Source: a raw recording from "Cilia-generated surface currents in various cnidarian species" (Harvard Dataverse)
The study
Live cnidarians of many groups (corals, anemones, zoanthids, octocorals, jellyfish and others) were filmed after a concentrated suspension of fluorescent beads was applied, to trace any water movement along the body surface. There are usually three specimens or colonies per species, with no recorded treatments or controls.

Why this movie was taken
It is one recording of that survey, specimen #3 of Parazoanthus axinellae, a zoanthid (colonial polyps, each with an oral disc fringed by tentacles; general knowledge). Beads of 63-75 µm are the bright dots, clumps or clouds, and discs when out of focus; glow enlarges them. Magnified colour-camera video under red fluorescence lighting; no tissue stain is recorded and cilia are not labelled. The round black border is the edge of the optics. Orientation, µm per pixel and time of bead application are unknown. 300 frames, 0.1668 s apart, from 31.0 to 80.9 s of a 221 s video, an excerpt chosen for a steady view; one frame in 5 kept, dark margins cropped. Beads may also move by sinking, leftover flow or the animal's own movements, and can stick in mucus; whole-view shifts and focus or brightness changes can come from the camera or operator.

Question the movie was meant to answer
Do beads on or near the animal's surface move, and if so where, in which direction and how fast, or do they stay in place?

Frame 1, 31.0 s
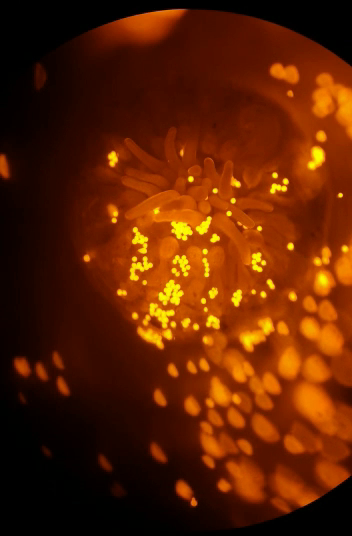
This is one polyp of the colonial zoanthid *Parazoanthus axinellae*, a hollow, fluid-filled column topped by an oral disc, with a central mouth inside a fringe of tentacles. In zoanthids generally, the tentacles catch particles with nematocysts and mucus, muscles working against the water-filled gut cavity extend or withdraw them, and a ciliated groove in the pharynx drives water inside. Whether cilia on the outer epithelium also move water or mucus along the body is what the beads test: steady, directed travel that persists while the body is still would suggest ciliary transport, whereas beads that stay put would suggest adhesion or weak surface flow.

The polyp is at least partly open, its slender, blunt tentacles spread at different angles from a crowded centre, so it is not fully retracted. The tentacles themselves carry few beads. Most sharp beads lie on the body surface beside the crown, many in tight clusters, probably held by mucus or sticking to one another. The larger, blurred discs are beads outside the focal plane, so they do not report flow at this surface. The mouth cannot be made out, and one frame cannot show whether any bead is being carried.

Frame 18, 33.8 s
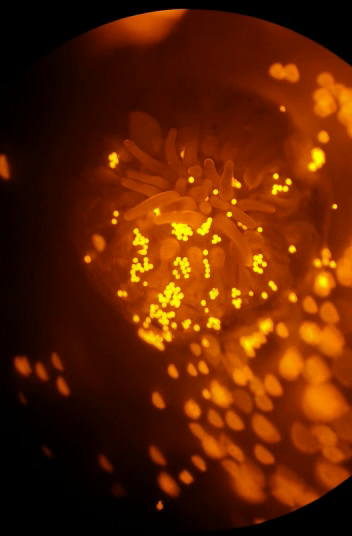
The polyp stays open while its crown eases slightly wider: a tentacle tip on the bead-crowded side moves outward by nearly half a bead width, and none shortens. Nearly all the sharp clusters beside the crown keep their arrangement over 2.8 s, apart from a slight shift shared with the body, though some over the middle and sparser side of the column may already edge away from the crown faster than the tissue bumps beside them. Adhesion in mucus probably holds most of them; weak ciliary flow could simply be unable to shift beads this large.

The water around the polyp moves much faster. Several blurred beads beyond the base drift from the bead-crowded side toward the sparser side, and one on the sparser flank descends away from the crown, the fastest at about two apparent bead widths per second. Others stay still, so the view itself is not sliding. The descending bead clears two sharp beads that hold their places, so moving water and held beads lie at different depths.

A large, very blurred particle meanwhile emerges over the crown and heads outward, the opposite way. Opposed layers already suggest circulating water, with sinking perhaps helping the descent, but an animal-driven current cannot be excluded.

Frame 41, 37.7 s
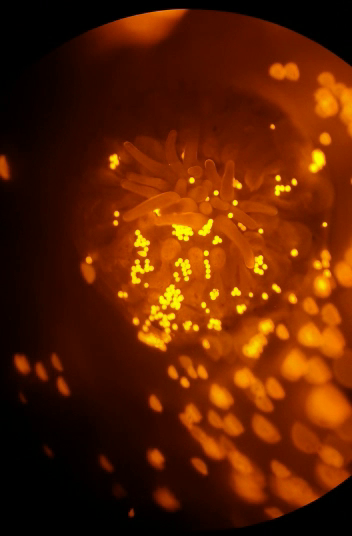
The polyp's crown keeps opening slowly, with tips on the bead-crowded side moving outward by about half a bead width, while beads begin to move over its skin. The column's rounded bumps shift by only a fraction of a bead width. Beads on the bead-crowded flank travel about half to more than one bead width away from the crown, and the lower part of one small clump separates from its neighbours and goes farthest. Clusters over the sparser half of the column edge the same way, much more slowly. Since the tissue marks do not keep up, general muscle relaxation or inflation cannot carry all these beads; loosening mucus, slow near-surface water or weak ciliary flow could, although the flank skin itself has no visible mark.

The water stays layered. Small beads beside the crown drift obliquely past the polyp, others beyond its base travel mostly sideways, and one still descends the sparser flank. The large, very blurred particle moving away from the crown fades from view, and another appears in its place. Layered or circulating flow fits these differing paths, but they do not reveal whether cilia contribute.

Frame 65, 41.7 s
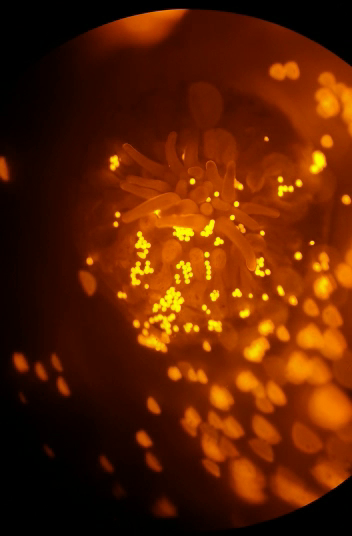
The polyp's crown opens further: tentacle tips on the bead-crowded side ease outward by half a bead width or more in 4 s, and one tentacle lying across the upper column sweeps gently toward the base. Muscle relaxation with fluid entering the tentacles probably does this. The column itself moves much less. Its rounded bumps shift by about a fifth of a bead width, whereas flank beads move nearly a bead width away from the crown and the separated group goes about a full width. Clusters over the sparser half of the column also slip past neighbouring bumps, by about a fifth of a width, while a short chain between two bumps rides with the tissue. Beads are therefore sliding over parts of the skin and stuck to others.

The water keeps flowing in opposing directions. Small, sharp beads beside the crown drift obliquely past it at roughly one bead width per second or less, and the bead descending the sparser flank slows almost to a stop. Meanwhile, several large, blurred particles emerge one after another at the crown's edge and travel the other way; the first fades as it goes. The repeated departures make the counterflow sustained. Circulating water at different depths is the likeliest cause, but outflow driven by the polyp cannot be excluded, since the mouth remains hidden.

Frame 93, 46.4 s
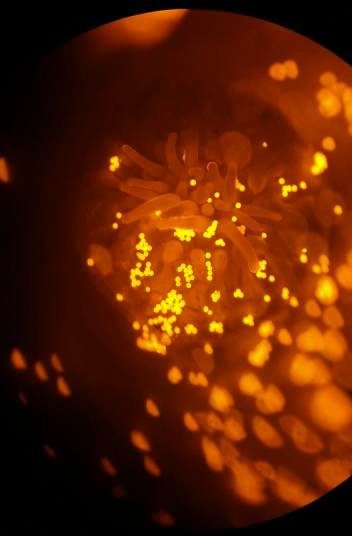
The water beside the polyp overturns. The bead that had descended the sparser flank stalls near its lowest point at about 42 s, turns, and climbs back toward the crown, gaining speed while growing larger and fainter as it changes depth. A second bead leaves the group beyond the column's base and heads toward the column, blurring in the same way. Blurred particles keep leaving the crown and fading, while small, sharp beads still drift obliquely inward. These paths fit one circulating loop better than outflow from the mouth. With touching 63-75 µm beads as a rough scale, the turning bead's descent alone spans about a millimetre, larger than the 0.2-0.5 mm ciliary vortices measured on other hexacorals (PMC7200650, PMC13319206), so bath circulation is likelier, though ciliary driving is not excluded.

On the polyp, the small clump that separated earlier keeps slipping away from the crown, gaining a little over a bead width in 4.7 s. Clusters over the column's sparser half slide the same way by up to two-fifths of a width past tissue bumps that hardly move. Yielding mucus, drag, sinking or weak ciliary transport remain possible. One small, sharp bead crosses the column the other way, toward the sparser side. Tentacle tips on the bead-crowded side continue to lengthen by about two-thirds of a bead width.

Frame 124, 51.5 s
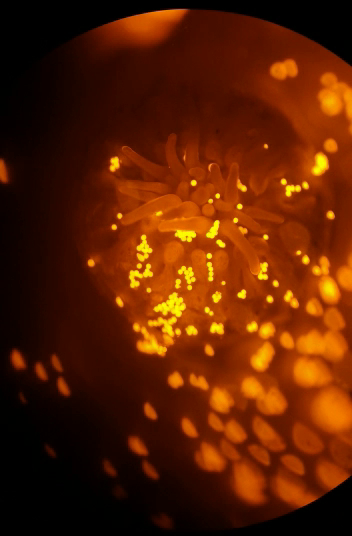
The polyp's skin still holds a chain and several clumps in place while other beads slide past them. The slipping clump near the column's base travels steadily away from the crown, gaining a little over a bead width in 5 s, and blurs, probably as it follows the column's curve out of focus. Clusters over the sparser half move the same way at about a fifth of that speed, past bumps that stay put. This fits patches of mucus yielding under drag or gravity; slow ciliary transport remains possible, but not the same everywhere, because the anchored chain lies beside the moving clusters. A small, sharp bead crosses the column toward the sparser side and starts to bend crownward. The crown keeps opening, more slowly.

Faint, blurred particles pass crownward along both flanks. The one on the sparser side is the bead that descended and turned earlier, now reaching the tentacles. Others leave the bead group beyond the base, while one already past the crown continues outward and fades. These broadly matching paths suggest a water layer sweeping across the whole polyp, so the earlier crown departures need not be mouth outflow. On the bead-crowded flank, a small bead that had drifted inward slows to a standstill. Overturning bath water explains this best, though ciliary input remains untested.

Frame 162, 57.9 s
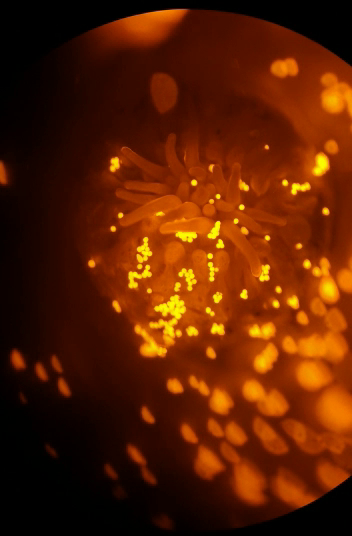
The water layer around the polyp still sweeps crownward and out past it. One blurred particle crosses the sparser side's tentacles and continues beyond the crown at roughly three sharp-bead widths per second. It is the bead that earlier descended that flank and turned, so it came from a loop beside the polyp, not from the mouth. On the bead-crowded flank, a small bead that had drifted inward and stalled now begins to move back outward, a second turn. Overturning bath water remains the simplest source, although a ciliary contribution is untested.

On the polyp, beads low on the bead-crowded flank creep away from the crown by up to about a bead width in 6.4 s, and a blurred clump on the opposite flank slides outward by about as much. Clusters over the column's sparser half slide about a third of a width past the bumps, while the chain and other clumps stay with the tissue. One small bead does the opposite: it climbs over the upper column toward the crown at about a third of a bead width per second. Gravity or column expansion alone cannot send neighbouring beads both ways; patchy mucus, slow near-surface water or local ciliary flow could. On the sparser side, one tentacle starts to lengthen quickly at about 55 s, gaining a bead width or more while its neighbour stays almost still.

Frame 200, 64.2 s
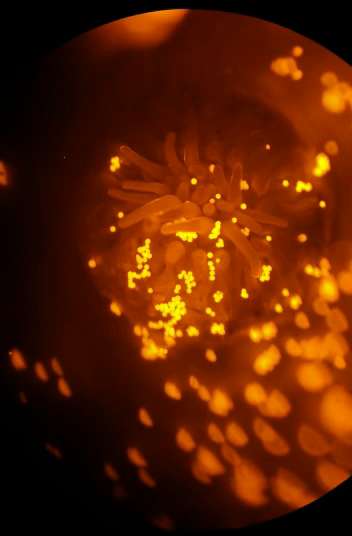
One tentacle on the sparser side keeps lengthening: its tip eases outward by about a bead width over 6 s, mostly before 61 s, while its neighbour barely moves. Other tips ease out by less. Because the change is so uneven, local muscle relaxation with fluid entering the tentacle's hollow core is more likely than swelling of the whole polyp, whose column bumps have almost stopped moving.

Beads low on the bead-crowded flank keep creeping away from the crown, by up to about a bead width, and one closes up with its neighbours. Clusters over the column's sparser half slide nearly half a width past the now-still bumps, and the bead strings there draw together. A small bead beside the anchored chain still climbs toward the crown at about a quarter of a width per second. With the tissue nearly still, stretch cannot explain this; mucus slipping in patches or slow near-surface flow can, and cilia may contribute.

The water still moves in layers. A blurred particle continues outward from the crown and fades by about 61 s, whereas two smaller, clearer beads enter beyond the crown and travel the opposite way at roughly two sharp-bead widths per second. Nothing on the polyp's surface moves at that speed, which again points to bath circulation, though sinking may contribute to the inward paths.

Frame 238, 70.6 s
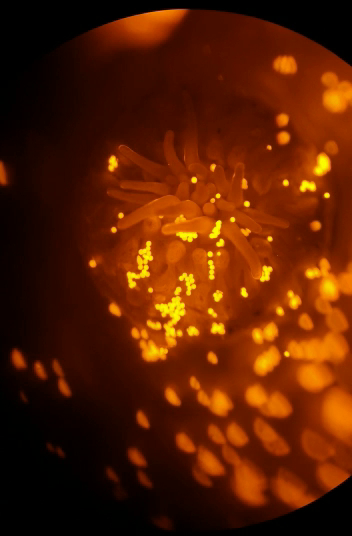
The polyp's fast-growing tentacle has almost stopped: its tip gains only a fraction of a bead width, as do its neighbours. The column tissue is nearly still, yet clusters over its sparser half slip another third of a bead width or so away from the crown, while the chain and nearby clumps stay anchored. The small bead beside the chain still climbs the other way but slows to about a sixth of a width per second as it nears a group just below the crown. Mucus patches moving separately fit this best; local ciliary flow is possible.

Beside the crown on the bead-crowded flank, two isolated beads move outward: a blurring one by about two and a half to three sharp-bead widths in 6.4 s, a sharper one by one to two. Both had earlier drifted inward, so they have turned and are leaving, the first while changing depth, as the sparser flank's bead did. The circulation therefore reaches both flanks.

The two beads travelling toward the polyp from beyond the crown slow from roughly two to just over one bead width per second, and the gap between them narrows. Strong suction by the mouth should speed them up instead, so this better fits bath flow turning near the polyp, perhaps with sinking. A small, sharp bead beyond the column's base drifts steadily toward the sparser side, past blurred beads that stay almost still.

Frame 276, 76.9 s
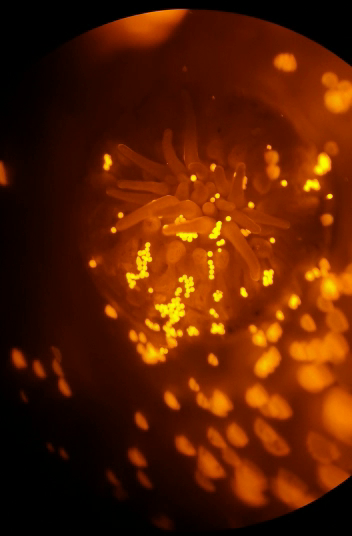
The polyp shows no sign of drawing in the two beads coming toward it from beyond the crown. They slow further, roughly halving from a little over one sharp-bead width per second, and the trailing bead keeps closing on the leader. They pass a small sharp bead that stays fixed throughout, so they are probably at a different depth. Slower water near the polyp or turning bath flow explains this better than suction by the mouth. No tentacle bends toward them.

A clump beside a tentacle on the sparser side moves outward by nearly a bead width while that tentacle's tip hardly moves, so loose mucus or slow near-surface water is likelier than tissue expansion. The blurred bead on the opposite side gains about two widths, continuing its outward turn in the water rather than riding the skin. Clusters over the column's sparser half slide more slowly, by about a fifth of a width, and the climbing small bead has nearly reached the group below the crown. Surface movement is thus fading over the column, with ciliary transport possible but unproven. Beyond the base, the small bead reaches the blurred clump and probably emerges past it, still drifting independently.

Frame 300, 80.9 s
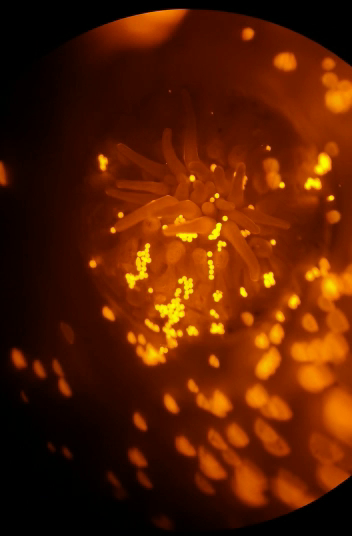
The polyp keeps its tentacles open and nearly still, and its surface moves beads only by slow creep. The clump beside a sparser-side tentacle gains nearly another bead width outward while that tentacle's tip scarcely moves. Over the column, the sliding clusters have almost stopped, and the small bead that climbed beside the anchored chain comes to rest against the group below the crown. Loose mucus or slow near-surface water still fits best.

The two beads near the crown slow again, to about a third of a bead width per second, and no longer close noticeably on each other. Meanwhile, two new blurred beads enter from beyond the crown at roughly one and a half to two bead widths per second, close to the earlier pair's starting speed. Slowing therefore probably reflects sheltered or turning water near the polyp, not the whole bath settling.

A faint particle on the sparser flank still drifts crownward, and a blurred bead leaves the clump beside the opposite flank the same way. Opposing layers persist, so bath circulation remains likeliest, with ciliary transport unproven.

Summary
This zoanthid polyp is a hollow, muscular column whose tentacles probably extend as muscles relax and gut-cavity fluid fills them. It stayed open from 31.0 to 80.9 s, and I saw no bead captured or swallowed. Its crown opened slowly: one tip on the bead-crowded side moved about three to four bead widths outward, mostly before 60 s, and a sparser-side tentacle lengthened quickly from about 55 to 61 s. A tentacle on the far side looks much longer, though focus may contribute.

The column tissue itself shifted less than one bead width and was nearly still after 58 s, so its rounded bumps serve as marks. Against them, a chain and several clumps stayed anchored, while clusters over the sparser half slid away from the crown, one by nearly three widths, until slowing after 71 s. Some flank beads moved outward faster, from the first seconds. One small bead climbed crownward beside the chain and came to rest below the crown.

The water overturned around the polyp. A bead descended the sparser flank, turned near 42 s, and left past the crown by 60 s; beads on the other flank also drifted in and turned out. Bath circulation probably drove most of this.

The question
Yes, beads move, in two distinct ways. On the column, some stay with the tissue and others slide away from the crown at about 0.05 bead widths per second; flank clumps reach about 0.3. One bead moves the opposite way at up to 0.5, slowing to rest.

Suspended beads move at about one to three widths per second at their fastest: inward or down the flanks, sideways beyond the base, then crownward and outward in another layer. Taking touching beads as 63-75 µm, these speeds are very roughly 5 and 25 µm/s on the surface and 100-250 µm/s in the water. I saw no fast, coordinated surface stream. The water loop spans millimetres, larger than the 0.2-0.5 mm ciliary vortices measured on other hexacorals (PMC7200650, PMC13319206), which favours bath flow. The cause of the surface slide stays unresolved: mucus, sinking, drag or weak cilia could each contribute, and there is no control with stopped cilia.

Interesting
1. Bead clusters slide over fixed tissue marks beside an anchored chain, and separate groups join into strings by 70.6 s. Mucus may be gathering in patches, an early step in surface cleaning. The sliding and joining are clear, the mechanism a guess; tissue folding is unlikely because the bumps hold their spacing. Stain mucus with a fluorescent lectin and repeat with cilia stopped, for example by vanadate, which suppresses beating in corals (PMC13319206).

2. Beads on both flanks make turns, sinking or drifting in and then leaving toward or past the crown while blurring. This could be bath convection or a polyp-driven loop. The turns are clear, the driver is not. Film the same bath with a dead or anaesthetised polyp, with light heating controlled, and track depth.

3. Tentacles lengthen unequally while beads are present, one by more than two bead widths in a few seconds beside an almost still neighbour. This could be recovery from disturbance or exploratory feeding. I am sure of the lengthening on the sides, less sure of the far tentacle. Film before and after adding beads, and compare bead-free water and food extract.

